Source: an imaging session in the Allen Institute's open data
# Success without visible control: a motor cortex cell that earned water without answering the cue

One cell near the surface of a mouse's motor cortex was linked to a motor that brought a water port to the animal's mouth. The port arrived on 156 of 162 trials. Midway there was a run of failures, then a recovery, and the cell kept succeeding after the task had been made about three times harder. It looks like learning.

Yet the cell was no brighter when its light moved the port than just before. A steady glow, slow drift and random flicker are enough to reproduce the whole performance. Another cell, which controlled nothing, came to brighten after the mouse drank, while the drinking itself grew more vigorous. The session shows what a patch of cortex does when reward arrives reliably but owes little to anything the cortex can be seen to do.

## The circuit and the task

Layer 2/3 of motor cortex is a recurrent network of excitatory and inhibitory neurons that feeds the deeper output layers. A brain-computer interface asks whether this network can find, among its many cells, the one that causes reward. Other work shows that it can. In mice expressing a calcium indicator, the chosen cell raised its activity within tens of trials, more than most surrounding cells did. It moved the port in brief bursts, with most of the travel in the last second before reward (Daie and colleagues, 2026, bioRxiv preprint).

Here a 20-week-old female mouse sat head-fixed in a tube. A two-photon microscope followed 29 hand-picked cells 58 times a second, 120 µm deep in primary motor cortex, around the top of layer 2/3. Three minutes of rest were followed by 28 minutes of the task. The mouse carried the gene-editing enzyme Cas9, but the records name no edited gene, indicator, cell type or stage of training. Brightness is therefore only a presumed measure of activity.

Each trial began with a tone. Whenever the conditioned cell, the one linked to the motor, was brighter than a threshold, the port advanced at a speed proportional to the excess. It had ten seconds to cover 7 mm, and a lick within two seconds then released water. The port stayed for at least three seconds, until the cell had been briefly near or below threshold, and withdrew about 0.7 seconds before the next tone. The gain from light to speed was lowered twice, ending at a third of its starting value. The mouse did its part: it collected 137 of the 156 available rewards, typically 0.18 seconds after the port arrived.

## The conditioned cell did not answer the tone

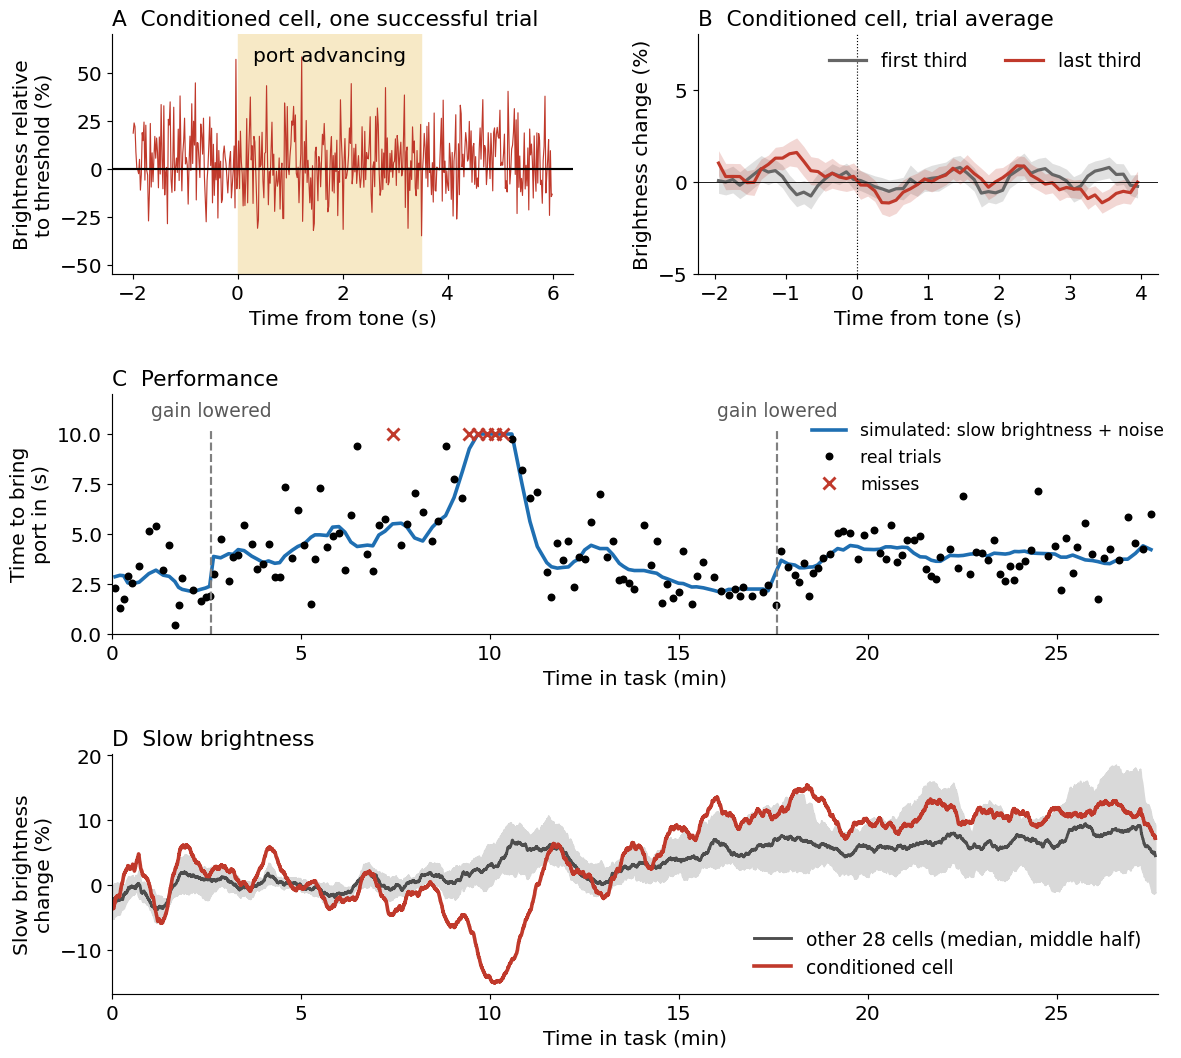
The conditioned cell looked the same inside and outside a trial (panels A and B; coloured bands around trial averages show standard errors). While the port advanced, its brightness differed from the two seconds before the tone by −0.1%, with a 95% margin of 0.6% either way. No response emerged with practice: the three thirds of the session gave −0.2%, +0.4% and −0.4%. Compared with all the time between trials, the cell was in fact 0.5% dimmer when it mattered. Nor did it finish trials with a burst. The last second supplied 29% of the port's travel, close to the 26% that a steady creep would give.

The port moved because of where the threshold sat. The cell's light varied by 15% from one frame to the next, and this flicker made up about 94% of its variance on timescales under a minute. The flicker grew with brightness in the way that photon-counting noise does. The threshold lay almost exactly at the cell's resting level, so 52% of frames exceeded it even at rest. Upward flickers pushed the port forward and downward flickers never pulled it back. The arrangement worked as a ratchet.

A simulated cell made of only the real cell's minute-by-minute brightness plus random noise succeeded on 157 trials, against the real 156 (panel C). Its median time to bring the port in was 3.85 seconds, against the real 3.83. Without the noise it succeeded on only 96. Even the cell's resting signal, recorded before the task began, would have succeeded on essentially every trial, although more slowly at the final gain.

A likely consequence, which this session cannot test, is that the circuit had little to learn from. Reinforcement can strengthen a pattern of firing only if that pattern changes the outcome, and here water came almost regardless. It is also possible that the cell fired in ways too faint to see. Such firing could not have done much to the port, which responded to this same light.

## Slow changes in glow made the failure and the recovery

What separated fast trials from slow ones was the cell's background level. Across the 85 trials at the middle gain, its brightness over the preceding half minute predicted how long the port would take, with a rank correlation of −0.72.

About ten minutes in, the conditioned cell sank 13% below its early level, while the typical other cell stood 3% above its own (panel D). The dip lasted about 100 seconds and held the cell well under threshold. Five of the session's six misses came in a row during it. When the glow returned, so did the water. A change in the laser or in the whole field cannot explain a dip this selective. One other cell faded by a similar amount, for about five minutes, at an overlapping time, and such slow swings needed no task: seven cells drifted by 10 to 19% during rest. A real fall in sustained firing is possible. So is a local shadow, such as a widening blood vessel.

The cell then brightened beyond its early level, and the time to bring the port in fell from 4.5 to 2.3 seconds at unchanged gain. By the last five minutes it was 11% brighter than early on. This is the best case for learning, since sustained firing would be a valid solution to the task. But the cell had gained about as much between trials as during them, and the median other cell had brightened by 7%. Ten of the other 28 gained more. Outside its private dip, the conditioned cell tracked the rest of the field with a correlation of 0.90.

The improvement was thus mostly a field-wide change that happened to carry the conditioned cell with it. Slow shifts of focus may explain the shared ups and downs, which followed each cell's sensitivity to depth (correlation 0.71), although the microscope's own estimate of depth barely registered them. Sensitivity to depth explains the net rise poorly (0.22), so a gradual change in arousal, blood flow or optics remains open.

## Only three cells stood clearly above the noise

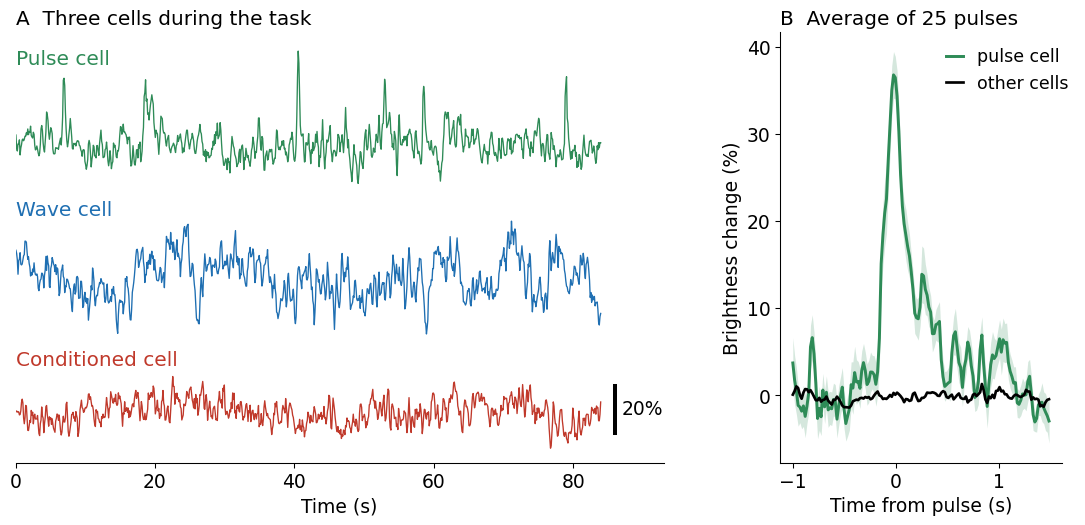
The field was faint, but it was alive. One cell, here called the pulse cell, produced 25 sharp upward events in 26 minutes and almost no downward events of the same size. These pulses, the ones large enough to detect, averaged 37% at their peak and were about 0.2 seconds wide. Each rose abruptly and left a small tail, still about 5% half a second later. The other cells stayed flat at those moments, which argues against a jolt of the brain or a flash of background light. This is the shape expected when a short burst of spikes admits calcium that is then cleared.

The pulse cell showed no clear interest in the task. Of its pulses, 36% fell while the port was advancing, a phase that took up 42% of the time. Thirteen of the 25 came within one early stretch of under five minutes, and two more appeared during rest. A second cell gave a dozen or more smaller upward events and few downward ones. In the other 27, including the conditioned cell, upward events had no clear edge beyond what photon noise produces, since that noise is itself skewed upward. Any weaker activity in them was hidden.

A third cell, the wave cell, behaved differently. It rose and fell continuously, each swing persisting for about a second. With flicker discounted, its fluctuations had a standard deviation of 6.8% in the task and 6.2% at rest, about three times those of the median cell. They were almost entirely its own: its average correlation with the other cells was 0.03. Such a signal could come from a neuron that fires steadily and varies its rate, so that single events merge.

## A bystander came to brighten after drinking

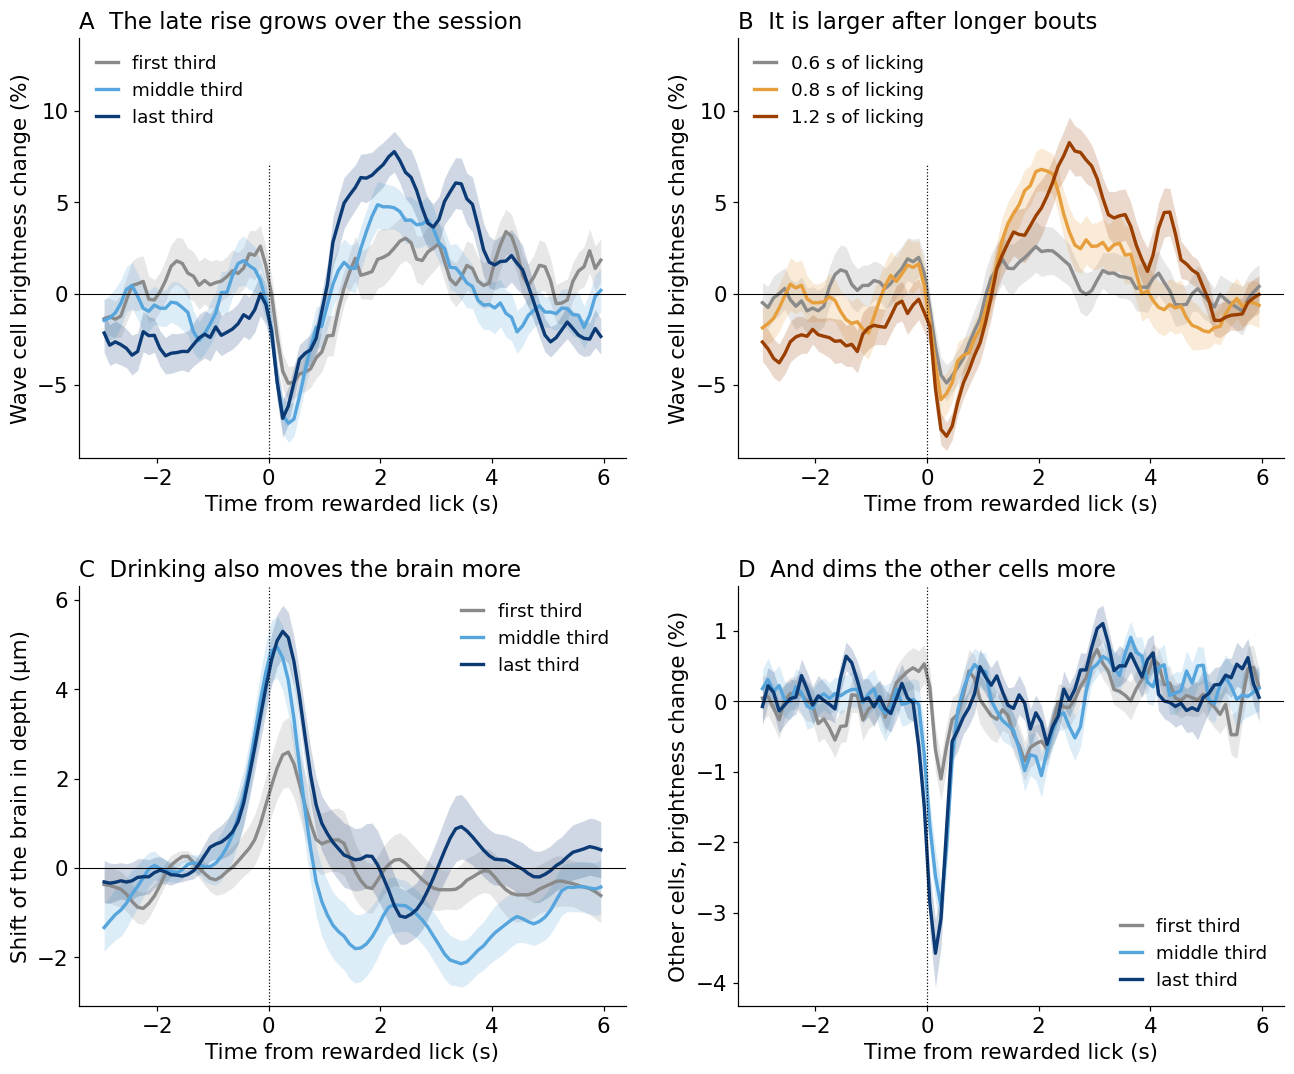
The wave cell dipped as the mouse began to drink and then rose, peaking about 2.3 seconds after the rewarded lick and 1.5 seconds after the licking stopped. Its late rise, the level 1.5 to 3.5 seconds after reward compared with a matching period before, averaged 4.6% over 127 rewards. That was the largest in the field and well beyond chance (p < 0.001).

The rise grew through the session, from 1.2% in the first third to 4.1% in the second and 8.6% in the last (panel A). It was positive on 49% of early rewards, which is chance, and on 88% of late ones. No other cell showed a reliable trend in this late period. A little over half of the growth came from more light after reward, and the remainder from less light while the port approached. Even in the last third, the part locked to reward made up only about a fifth of the variance in the cell's swings.

The rise also reflected how much the mouse licked (panel B). After short, medium and long bouts of unbroken licking, lasting about 0.6, 0.8 and 1.2 seconds, it measured 1.4%, 4.8% and 7.7%. Continued licking was not needed, since the rise was 5.5% on the 43 trials with no licks in the late period. On 16 trials when the port arrived but the mouse left the water uncollected, the rise was absent (−0.1%, standard error 1.7%).

Movement of the brain during the rise accounts for only part of it. With motion and licking at the time discounted, 3.6% remained. With everything shared with the other cells also discounted, 2.7% remained.

The drinking that preceded the rise, however, changed over the session. From the first third to the last, licking quickened from 7.0 to 8.2 licks a second. The shift of the brain at the rewarded lick doubled, from 2.3 to 5.0 µm (panel C), and the brief dimming of the other cells deepened from 0.3% to 2.5% (panel D). More vigorous bouts were followed by larger rises, and allowing for vigour removed a third to a half of the growth. The wave cell may therefore have been responding in a fixed way to a changing movement.

Other work has found that reward responses in motor cortex change with experience in ways that depend on cell type. Over days of conditioning, inhibitory neurons expressing the peptide VIP responded more reliably to reward, while pyramidal cells habituated (Lee and colleagues, 2022, eLife). One guess is that the wave cell is a steadily active interneuron that is held down during approach and drinking and rebounds afterwards. A deeper dip and larger rise after longer bouts would suit that idea.

Two observations call for caution. Licks that brought no new water were also followed by a small hump, of about 3%, so the cell may mark the end of a movement and not reward itself. And its swings rose no faster than they fell. A nearby blood vessel responding to each bout could give a similarly delayed, symmetrical signal. The growing lock to the trial is well supported in this one cell, but its origin in spikes is not established.

## The apparent reward response follows licking and tissue movement

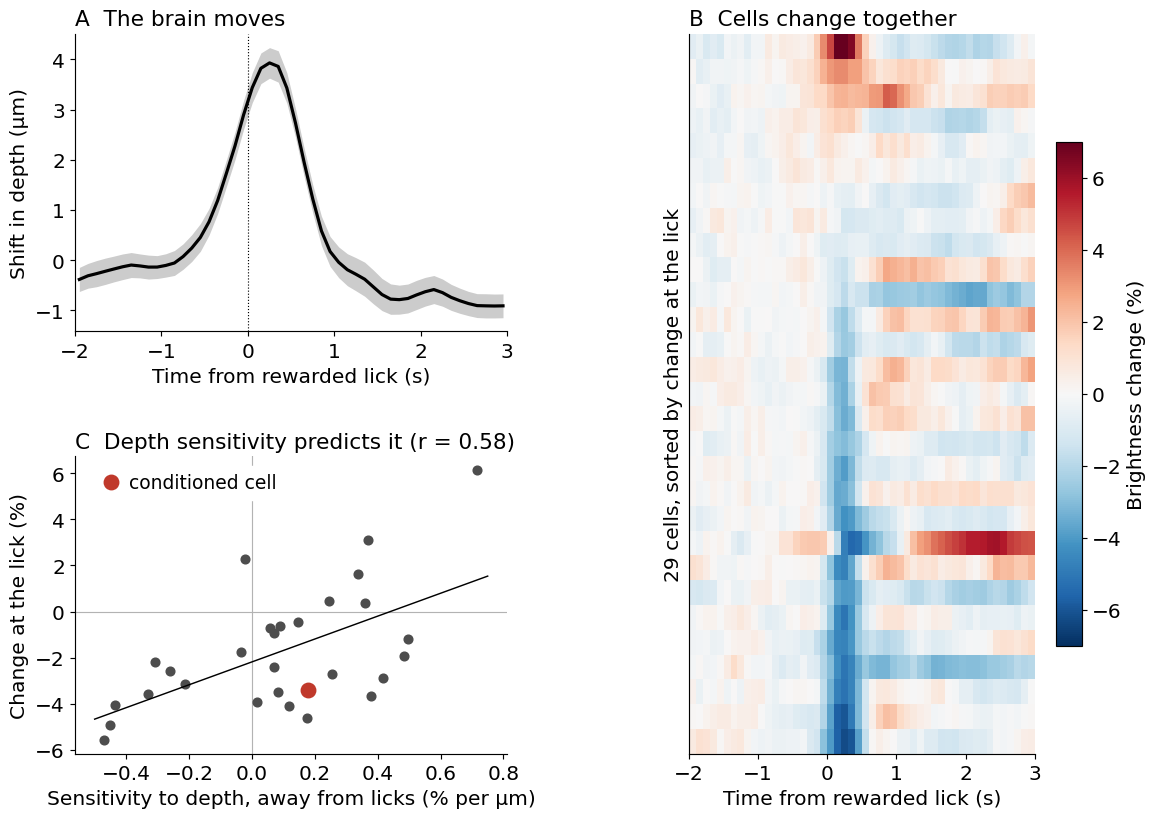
At first sight the population responded strongly to water. In the half second after the rewarded lick, 20 of the 29 cells dimmed and four brightened, by up to about 6% in either direction. The dimming was deepest at 0.27 seconds and largely over by half a second. It came at nearly the same moment across cells, with no evident sequence passing through them (panel B).

At that moment the brain shifted in depth by an average of 3.7 µm (panel A). A cell lying slightly to one side of the focal plane brightens with such a shift, and a cell on the other side dims. Shifts of several micrometres are known to create false signals in behaving mice, most severely in small structures (Ryan and colleagues, 2020, Journal of Physiology). Here each cell's sensitivity to depth, taken from periods away from licks, predicted its change at reward with a correlation of 0.58, about a third of the variance between cells (panel C). Sensitivity during the earlier rest period predicted it too (0.47). And 123 lick bouts that released no water produced nearly the same pattern across cells (0.86), at about half the size and with about half the shift in depth.

The pattern therefore belongs to licking, and much of it is probably the jaw and tongue tugging on the tissue. Depth is not the whole account. Cells insensitive to it still dimmed by about 2%. The conditioned cell dimmed by 3.4% when its depth sensitivity alone would have made it slightly brighter. Sideways movement and blur could supply this remainder, as could a brief shared inhibition.

## The field dimmed slightly as each trial began

In the first second after the tone, 16 of the 29 cells dimmed significantly, and the median change across the field was −0.9%. Only the wave cell hinted at excitation, rising by about 2% in the first half second before it sank during the port's approach. This differs from the published experiments, in which many neurons were modulated at the cue strongly enough that they could have driven the port.

The tissue also became less steady. The image's match to its reference fell around the tone on 89% of trials, by 10% on average, which suggests that the mouse stirred as the port withdrew and began its approach. The effect of the sound cannot be separated from these events. Half or more of the dimming survived allowance for measured motion. A weak suppression of the local network is possible, but so are fast movements that were not captured and absorption of light by blood. An effect this small and this widespread does not identify a neural mechanism.

## Rest and task share a pattern, probably for a mechanical reason

Pairs of cells were only weakly correlated, averaging 0.06 at rest and 0.07 in the task. Which pairs moved together was nevertheless well preserved. Across all 406 pairs, the resting and task patterns correlated at 0.71, whereas scrambling the cells' identities never gave more than 0.22.

Such stability is often read as the mark of fixed wiring that constrains both spontaneous and evoked activity. Here geometry offers a simpler account. Cells with the same sensitivity to depth brightened together, and cells with opposite sensitivities moved in opposition. This alone predicted the pairwise pattern with a correlation of 0.80 in the task and 0.62 at rest, although a weaker resemblance between the two states (0.46) remained once it was discounted. The brain was moving in both states, with an estimated standard deviation in depth of 2.5 µm at rest and 3.1 µm in the task. What these cells mainly had in common was probably their position relative to the focal plane. The wave cell, with the largest signal of all, stood almost entirely outside that pattern.

## What this session supports

In this one mouse, high and improving performance required no trial-timed activity from the conditioned cell. That is no evidence that this cortex, or this mouse line, is unable to learn. A brighter cell did bring water sooner, but noise alone nearly always brought it in time, so the task asked little of the circuit. The one distinctive signal that grew belonged to a bystander and followed drinking. If it is neural, a cell in upper motor cortex fell into step with the sequence of approach and reward within half an hour, even though its own activity earned nothing. Whether the circuit changed, or only the way the mouse drank, remains open.

